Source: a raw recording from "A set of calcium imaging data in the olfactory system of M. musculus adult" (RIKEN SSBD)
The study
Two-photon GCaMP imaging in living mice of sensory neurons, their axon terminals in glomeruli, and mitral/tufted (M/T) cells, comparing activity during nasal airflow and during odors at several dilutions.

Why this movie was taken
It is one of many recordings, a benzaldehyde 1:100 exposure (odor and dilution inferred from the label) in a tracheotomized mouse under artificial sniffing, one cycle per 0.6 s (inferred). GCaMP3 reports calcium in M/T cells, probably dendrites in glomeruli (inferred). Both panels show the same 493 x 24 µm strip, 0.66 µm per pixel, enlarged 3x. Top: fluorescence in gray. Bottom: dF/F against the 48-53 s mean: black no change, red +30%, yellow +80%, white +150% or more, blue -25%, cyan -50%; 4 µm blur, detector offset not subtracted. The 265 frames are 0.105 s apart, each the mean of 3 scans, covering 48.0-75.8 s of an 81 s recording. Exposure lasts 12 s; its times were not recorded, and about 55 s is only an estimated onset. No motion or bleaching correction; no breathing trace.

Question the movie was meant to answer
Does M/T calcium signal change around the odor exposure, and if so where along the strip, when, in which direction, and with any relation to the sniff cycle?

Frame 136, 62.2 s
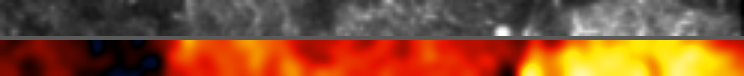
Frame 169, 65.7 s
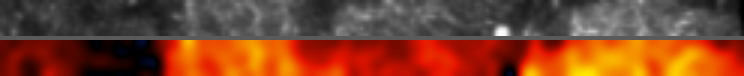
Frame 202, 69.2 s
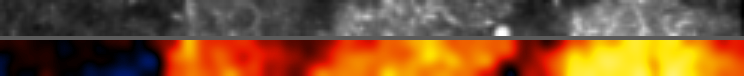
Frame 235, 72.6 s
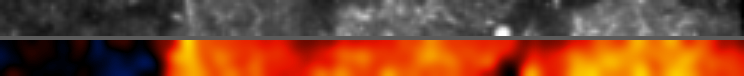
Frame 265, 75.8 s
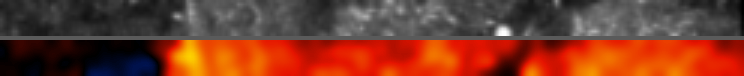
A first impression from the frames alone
The weakest odor responder gives a large, smooth response at odor end that largely drops the sniff rhythm. Frames show the central tuft at about +20-25% with a sniff-paced swing during the probable exposure. It then rises to about +50% near 67-68 s and is still about +34% at 75.8 s with little rhythm, while its neighbours keep pulsing or fall. GCaMP3 decays far faster than 8 s, so M/T activity or another calcium source must persist. Inference: the tuft may switch from sniff-locked drive to a self-sustained state, by release from inhibition, dendrodendritic recurrent excitation or long-lasting depolarization. Off-responses of some M/T cells are known, but a whole tuft losing its rhythm as it rises is less expected. A valve-related airflow change remains possible.

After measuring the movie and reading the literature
After odor ends, one glomerulus nearly stops pulsing
When a strong 12-second smell ends, one small relay station in the mouse's smell center raises its calcium signal further, keeps it up for at least 8 seconds, and nearly loses the sniff-paced pulse it had even before the smell.

What cannot be tested comes first. There was no blank trial, no sensory-terminal movie, no other odor or animal, and the likely source paper could not be read. Four trials of one field make one glomerulus.

Within that limit, the event is real. A strong benzaldehyde pulse starts near 55 s and, judged from the fall of the left region, ends near 67 s. The central glomerulus responds weakest at onset (+29 to +53% across trials at 56-58 s), stands at +43 to +65% late in the odor, then in 4 of 4 trials climbs at odor end to +96 to +111% and is still +69 to +80% at 73-76 s. The rise starts 11.8-12.0 s after odor response onset, and is later in the one trial with clearly later odor. Nearly all pixels rise (98-100%), while neighbors fall at the same moment. Focus change, drift, stray light and averaging do not explain it.

The rhythm result holds with a narrower scope. Before odor this glomerulus pulsed with the artificial sniff at 7.5-8.2% of baseline and during odor at 9.4-10.8%; after odor the figure is 1.5-2.4% against floors of 1.4-1.8%, in 4 of 4 trials. Added test rhythms of 4% and 8% were recovered, and the third glomerulus pulsed at 17-24%, so sniffing continued. At similar brightness the rhythm was large during odor and small after it (trial 12: 10.2% at +64%, 1.9% at +76%), which argues against indicator saturation. Against a stronger claim: a small pulse may return in trial 13 (2.9% against 1.4%), and the rhythm loss is not unique, since the adjacent strip at x 280-340 also drops below half its pre-odor amplitude while active, and the first glomerulus does so while dim.

Fluorescence falls with a time constant under 1 s elsewhere but 11-14 s here, so some drive or calcium entry must continue. Its origin is open. A bulbar state, through release from inhibition or persistent depolarization, is plausible. So is tonic sensory input: the third glomerulus keeps an enlarged pulse, a sign of lingering odor or after-effect, and glutamate drive can be tonic and uncoupled from breathing (PMC8059884), the nearest paper I opened. OFF responses near glomeruli (PMC3578271) and M/T decrement cells (PMC6397952) are known; an odor afterimage is known to me by title only. What remains new is the change at odor end from paced to nearly unpaced while activity rises. I rate it a reproducible new case of a known kind, seen in one glomerulus, cause untested.

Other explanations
1. Tonic sensory input after odor (residual benzaldehyde, falling concentration entering this receptor's effective range, or receptor-neuron rebound), about 0.4. For: G3 pulses at 17-24% after odor against 3-5% before, so odor or its after-effect lingers; glomerular glutamate can be tonic and uncoupled from respiration (PMC8059884). Against: must be tonic in C while phasic in G3. Not excluded.

2. Release from inhibition, about 0.3 as a component (overlaps the bulbar reading). For: C rises as L and x 522-540 fall. Against: C was net excited during odor, and release alone does not explain loss of the pre-odor rhythm.

3. Valve or mean airflow change at odor end, about 0.05. Against: G3 keeps pulsing near 1.7 Hz and L returns to near baseline. Blank trial not available, so a flow-only effect is untested.

4. Indicator saturation hiding the rhythm, about 0.03. Tested at similar level: in trial 12 C at +64% during odor pulses 10.2%, at +76% after odor 1.9% (floor 1.6); trial 13, +67% gives 10.2, +75% gives 2.9 (floor 1.4). G3 reaches about +300% and still pulses.

5. Focus or lateral shift, less than 0.03: stable bright body, small shift, near-uniform rise, opposite sign in neighbors.

6. Light spill from neighbors, less than 0.02 for C, since neighbors fall as C rises. Spill from C could explain part of the x 280-340 signal; not separable.

7. Averaging or display processing, less than 0.02: see tried_and_rejected.

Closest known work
Nearest opened: PMC8059884 (matching passages read), glutamate imaging onto M/T dendrites in mice. Same: many glomerulus-odor pairs are tonic without respiratory coupling, and some increases fall slowly after odor. Differs: the tonic, uncoupled signal is described while odor is present. Left as new: the switch at odor offset from rhythmic to elevated and nearly rhythm-free, including loss of the pre-odor rhythm.

PMC3578271 (opened, passages): juxtaglomerular neurons with OFF calcium responses, tied to offset by varying duration. Differs: transient, single cells, 2 s odor.

PMC6397952 (opened, passages): M/T cells responding to concentration decrements. Differs: spikes, concentration steps, single-sniff scale.

PMC6597857 (opened, passages): M/T excitation that can outlast a 4 s sniff interval, and small transients just after odor, mentioned in Methods. Differs: no offset switch seen.

PMC3761593 (Patterson et al. 2013; title only, cited; could not be opened): odor representations that 'persist as an odor afterimage'. Possibly the nearest to the persistent part; rhythm not checked.

PMC4254087 (abstract only): mitral bursts over 100 s, asynchronous between cells and mostly entrained.

Opened, no relevant offset passage found with the words searched: PMC4585128 (26), PMC7335155 (25), PMC11908152 (22), PMC4672005 (33), PMC5719977 (27), PMC10957668 (28).

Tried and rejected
Projection, averaging, excerpting: each frame averages 3 scans (0.105 s against a 0.6 s cycle), identically before and after odor, and the same frames show G3 pulsing, so averaging cannot remove the rhythm selectively. Spatial averaging is excluded by small blocks, clipping by zero clipped C pixels, the dF/F color map by measuring the gray panel. The excerpt ends at 75.8 s of 81 s, so full recovery is not seen; baseline is only 48-55 s.

Also rejected: focus or lateral shift (6, 10), spill into C (11), slow indicator decay (34), insensitivity after odor (injected sinusoids, 14), altered sniff frequency (9, 14), a few bright pixels (34), saturation (level comparison, 35).

My own earlier claim that the loss of baseline rhythm is peculiar to C among active regions failed the per-column test (x 280-340 also loses it) and is withdrawn. Phase relative to inhalation is not usable: no breathing trace. A check's printout was cut off in trial 12; a check covers all four.

